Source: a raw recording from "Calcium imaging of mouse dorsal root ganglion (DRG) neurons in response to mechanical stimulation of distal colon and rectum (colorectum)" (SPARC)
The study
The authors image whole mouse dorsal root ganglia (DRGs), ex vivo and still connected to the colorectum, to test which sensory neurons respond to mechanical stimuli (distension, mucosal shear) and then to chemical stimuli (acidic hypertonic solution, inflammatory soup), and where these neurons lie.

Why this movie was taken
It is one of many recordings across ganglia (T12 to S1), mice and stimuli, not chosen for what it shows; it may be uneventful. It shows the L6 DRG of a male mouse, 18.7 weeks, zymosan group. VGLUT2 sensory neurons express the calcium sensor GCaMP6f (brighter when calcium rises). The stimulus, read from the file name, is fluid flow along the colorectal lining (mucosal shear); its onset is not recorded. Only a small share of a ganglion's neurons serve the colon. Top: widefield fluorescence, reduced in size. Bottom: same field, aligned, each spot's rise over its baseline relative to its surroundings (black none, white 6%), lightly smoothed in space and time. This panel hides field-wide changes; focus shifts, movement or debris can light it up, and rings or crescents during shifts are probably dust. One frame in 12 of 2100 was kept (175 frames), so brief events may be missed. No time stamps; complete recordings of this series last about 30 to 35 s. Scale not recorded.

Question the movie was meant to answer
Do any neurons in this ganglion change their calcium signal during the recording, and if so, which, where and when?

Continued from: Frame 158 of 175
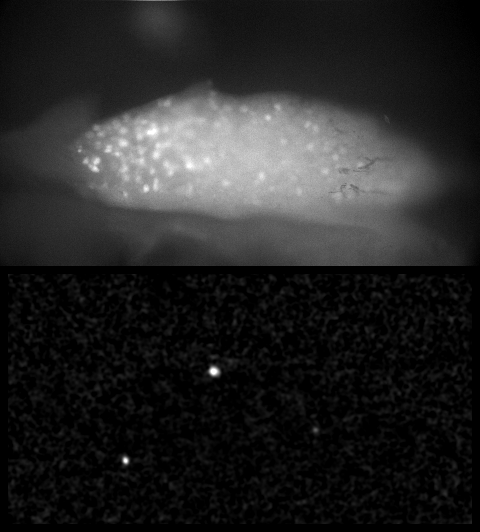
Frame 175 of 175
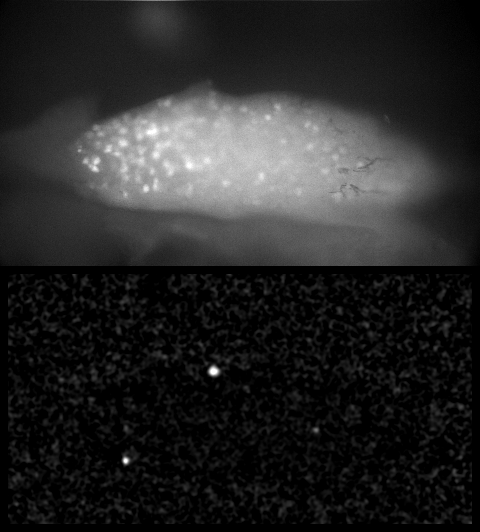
The ganglion ends the recording with two neurons holding their calcium high and no new soma clearly joining. Over the last 3 s or so (assuming 30 to 35 s in total), the upper-middle soma stays at the display ceiling and the lower-edge one remains strong and nearly level, so each has been raised for about 10 s or more. Since other somata cleared their calcium within about one to five seconds, continued spiking probably maintains both plateaus. The weak, compact signal toward the pigmented end persists in one place at a steady level, so it is probably a sparsely firing neuron. The rougher final background is noise.

Across the movie, then, about ten neurons clearly change their calcium, some in brief bursts and others in bouts lasting up to about 18 s, while most of the ganglion stays quiet. Most start and stop separately, and some were active before any likely flow onset, so ongoing spontaneous firing is probably part of the picture. The near-joint start of three cells early on is the best candidate for a shear response, but without a recorded onset it is not proved.

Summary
Spikes from a sensory ending can invade the soma, open voltage-gated calcium channels and brighten GCaMP6f; clearance dims it after firing stops. Here about ten scattered neurons did this, mostly independently, while most of the ganglion stayed quiet (times assume 30 to 35 s in total).

Three somata were weakly raised at the start. An upper-middle neuron peaked at 3 to 4 s and decayed over 4 to 5 s. The lower-edge soma and the upper-middle cell's partner fired next; then at 5 to 6 s three separate somata (central, toward the crowded end, toward the pigmented end) started almost together. The central one stayed raised for about 18 s, clearing at 22 to 26 s. Its neighbour gave a strong, brief transient at 10 to 13 s. The soma deep in the crowded end rose at about 10 s, dipped, and held a bout of about 14 s from roughly 14 s. A neuron between the centre and the pigmented end fired strongly for about 3 s near 17 to 21 s. Another upper-middle soma rose steeply at 18 to 22 s and, with the lower-edge soma, was still raised at the end.

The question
Yes: about ten neurons clearly changed their calcium. The evidence includes the upper-middle transient (frame 25), the recruitment (frame 32), the central plateau and its end (frames 46 to 137), its neighbour's burst (frames 59 to 73), the deep crowded-end bout (frames 86 to 158), the transient between centre and pigmented end (frames 98 to 125), and the late upper-middle and lower-edge bouts (from frames 110 and 117 to 175). A few weaker cells are probable, including the late one toward the pigmented end. Alone, the movie cannot show that flow caused any of this. Companion recordings of the same ganglion make colonic service probable for the upper-middle partner and the cell toward the pigmented end, and plausible for the one near the crowded end.

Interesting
1. The recruitment at 5 to 6 s may mark flow. In a companion shear recording, the cells toward the crowded and pigmented ends and the upper-middle partner switch on nearly together; in distension recordings, the partner and the cell toward the pigmented end rise at regular intervals, as pressure steps would drive them. In such preparations, L6 holds most colorectal afferents, and about 18% respond to both shear and distension (PMC6513768). Confidence is moderate for their mechanosensitivity, low for the onset: the cluster alone could be chance, and the partner rises almost a second early. Test: record the flow valve with the images.

2. Other activity probably does not need flow. Three somata were raised in frame 1, two upper-middle cells fired before the recruitment, and the deep crowded-end soma is also raised at the start of the companion shear recording. In inflamed mice, nerve block silences such ongoing transients (PMC11017743); zymosan could act similarly. I am fairly sure of the recurrence, unsure of the cause. Test: record without flow, in control mice, and with the nerve blocked by tetrodotoxin.

3. The central neuron holds a plateau for about 18 s, then clears within about a second, suggesting tonic firing that stops. I am moderately confident; calcium does not count spikes, and GCaMP6f merges them at 8 Hz (PMC6513768). Test: record electrically from the soma or axon during imaging.

4. Several active neurons are not among the brightest at rest; the strong responder between centre and pigmented end is invisible in raw fluorescence until it fires. They may have low reporter or low resting calcium, or relative change may favour dim cells. Confidence is low. Test: measure reporter level independently, then retrogradely label colonic afferents and identify their subtype.

